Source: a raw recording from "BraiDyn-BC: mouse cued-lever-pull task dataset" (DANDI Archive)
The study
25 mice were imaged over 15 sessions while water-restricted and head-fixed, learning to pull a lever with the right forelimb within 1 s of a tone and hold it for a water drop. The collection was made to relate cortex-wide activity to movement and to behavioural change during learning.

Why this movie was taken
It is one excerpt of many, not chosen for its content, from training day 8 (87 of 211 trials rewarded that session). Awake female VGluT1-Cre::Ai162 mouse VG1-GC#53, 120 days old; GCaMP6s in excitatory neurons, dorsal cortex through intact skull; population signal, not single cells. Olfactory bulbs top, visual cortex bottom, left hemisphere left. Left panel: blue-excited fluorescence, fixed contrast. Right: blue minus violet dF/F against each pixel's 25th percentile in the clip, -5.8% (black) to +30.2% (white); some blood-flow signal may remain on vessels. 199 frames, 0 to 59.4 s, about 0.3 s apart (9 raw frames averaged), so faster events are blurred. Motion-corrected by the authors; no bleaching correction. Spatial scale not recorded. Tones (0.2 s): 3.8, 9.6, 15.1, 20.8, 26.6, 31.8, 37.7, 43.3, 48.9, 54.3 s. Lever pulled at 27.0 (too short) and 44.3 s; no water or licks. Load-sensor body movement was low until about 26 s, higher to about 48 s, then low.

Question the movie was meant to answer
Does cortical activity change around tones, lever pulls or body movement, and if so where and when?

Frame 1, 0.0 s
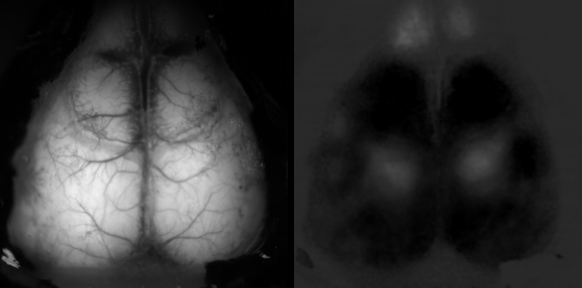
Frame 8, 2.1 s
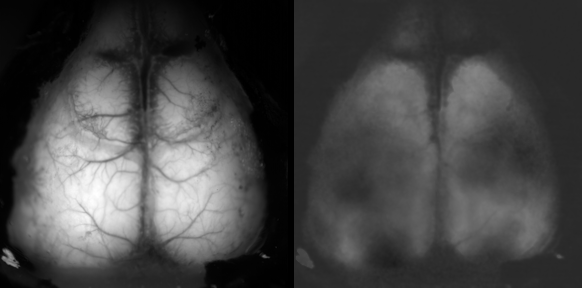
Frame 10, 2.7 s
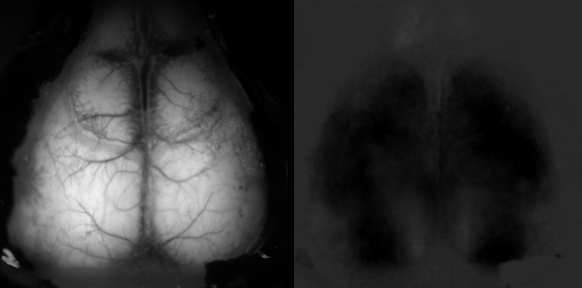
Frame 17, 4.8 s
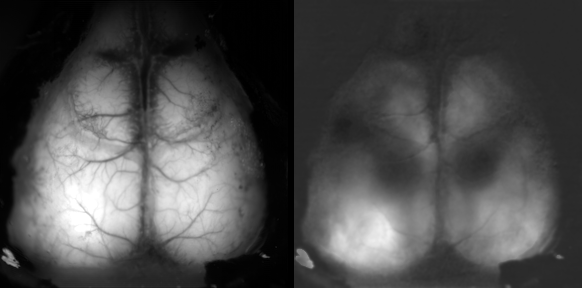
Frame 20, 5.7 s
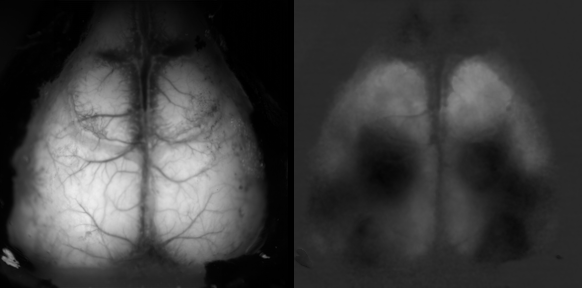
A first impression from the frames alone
Large rapid swings shrink during movement and stay absent for about 8 s after the body stills. Frames: before about 26 s, frontal, retrosplenial and visual cortex rise and collapse within 0.3-0.6 s. During movement the activity is more sustained, and from 48 s to 56 s only slow changes occur before a sharp frontal surge at 56.4-56.7 s. Established: active states reduce slow synchronous fluctuations. Inference: arousal or neuromodulatory tone may outlast the movement measured by the load sensor and hold cortex in the desynchronised mode. The delayed return is the part worth following up.

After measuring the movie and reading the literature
Cortex stays calm briefly after one movement bout
In one clip of one mouse, large rapid swings of activity across the cortex nearly vanished when the animal moved and stayed away for about eight seconds after its body stilled, but in other clips such swings usually came back within about two and a half seconds when the timing could be seen, so the delay is not shown to be a rule and its cause is untested.

When a mouse sits quietly its cortex tends to rise and fall together in large waves, which shrink when it is active or alert. The reader saw, in one clip, that the waves took about 8 s to return after the body stilled.

The tests that would settle the cause, pupil size and face motion, could not be run. The test of repetition mostly went against a general rule: of 16 movement offsets in four other awake clips, nine had no surge before movement resumed, and six of the remaining seven showed one within about 2.4 s. The seventh, at 8.6 s, had lever pulls in between.

In this clip the observation itself holds, once. Frame-to-frame change was 4.2-5.5% in every 8 s window of the quiet start, 1.9% in movement, and 1.3% in the 8 s after load fell. The longest calm run was 1.2 s at the start, then 10.8 s, from 45.6 to 56.4 s. Raw blue fluorescence agrees and there is no image shift or drift of consequence. Averaging is the same throughout, but hides anything faster than about 1.7 Hz. Frontal cortex was not silent: a slow rise reached about 16% at 50-55 s. What was missing was the fast, widespread component.

The olfactory bulb offers a clue. Its signal is low at 4-24 s, raised in movement and still at 48-55 s, and falls about 1 s before the frontal surge. It opposes fast cortical change here and in three of four other awake clips, and the source paper says the bulb follows the pupil in its example session. Against this, the bulb dips near 50 s with no waves, and is high at 0-2 s while waves are present. Persisting alertness, or unseen face or sniffing movement, is therefore an inference for this bout only.

Another reading is as good: the start was the unusual part. Four of four tones went unanswered, late in the session, and missed trials are known to carry stronger low-frequency activity (PMC7758730). Calm runs of 3-15 s are common in other clips, as are 8 s windows near 1.3%, and load predicts weaker swings in only two of four.

The parts of the source paper read do not analyse this. The nearest opened paper, PMC10089924, already aligns return of slow activity in visual cortex to movement offset. What is left is one cortex-wide example with a long lag, and the bulb as a possible marker to test against pupil and face motion across the dataset.

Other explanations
Rivals overlap with the main reading and each other, so likelihoods do not sum to 1.

1. Undetected face, whisker or sniff movement until about 55 s, so no true 'after' (about 40%). For: lateral/anterolateral cortex and OB active at 50-55 s; whisking can outlast walking by 1-3 s (PMC10238096). Against: body load flat at 0.2. Untested: face video.

2. Drowsy/disengaged before, woken at 26 s, so that the wave-filled start is the odd part and 8 s of calm is ordinary waking (about 45%). For: 4 of 4 tones missed without a pull before 26 s; late in the session (raw frames 50551-52341 of 54000); low-frequency power is higher in missed trials (PMC7758730); the same mouse on day 10, engaged, has 8 s windows of only 1.25-2.57. Against: 5 of 6 later tones also failed as misses, and both tones after 48 s, one of them in the calm stretch, had no pull. Untested: pupil, longer record.

3. Chance long gap between surges (about 20%). For: low runs of 3-15 s are common in other clips, and most other observable returns were quick. Against: no run above 1.2 s in this clip's quiet start.

4. Artefact of blood-volume subtraction, motion, bleaching or display (under 5%). Against: raw blue agrees, shift at most 0.05 px.

5. Epileptiform events before 26 s (under 5%). Against: authors report no aberrant short, large events in the recorded animals. I did not test event widths.

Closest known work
Nearest: PMC10089924 (opened, passages read): visual cortex LFP aligned to movement offset in mice; 2-7 Hz power rises in the return to low arousal, and deleting astrocyte Adra1a reduces it. Same: resynchronisation after movement offset. Differs: one area, LFP, other band. Left as new: only a single cortex-wide calcium example with an unusually long lag, and the olfactory bulb as an in-frame correlate.
PMC7758730 (opened, passages): wide-field calcium in task mice; 3-6 Hz power is global, higher in missed trials and with small pupil; rewards desynchronise for long. Same: global state and disengagement. Differs: faster band, not aligned to movement offset.
PMC10238096 (opened, passages): cholinergic/noradrenergic axons track movement bouts; whisker movement lasts 1-3 s past walking. Differs: axon imaging.
PMC6331430 (review, opened, passages): low-frequency fluctuations reduced in active states; activated states also occur in quiet wakefulness without movement, with pupil dilation.
PMC5883328 (opened, passages): wide-field voltage; time-dependent, region-specific locomotion effects.
PMC5854659 (review, opened, passages): pupil, neuromodulators and cortical state.
PMC4425590 (Vinck 2015) and PMC4718218: not in the open collection. From memory, Vinck separates arousal from locomotion using the stationary period after running; a lead, not a test, and it may already cover the main idea.

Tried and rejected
Motion, drift, saturation and blood-flow subtraction as causes (rejected). OB as scattered or subtracted frontal light: frame-difference r 0.10 with frontal and the correlation survives regression (not supported). Global mean dF/F was not used because slow movement-related rises dominate it. A general 8 s delay: 6 of 7 uncensored offsets in other clips returned within about 2.4 s (not supported, though 2 s bins and short quiet bouts make it a weak test). Load as a general predictor of fast change: fails in 2 of 4 other awake clips. Anaesthetised clip as a positive control for big swings: RMS only about 2, so not one; the first 26 s of the main clip showed that the measure detects visible swings. Not run: event-triggered OB before surges in other clips; pupil or face motion (not supplied).

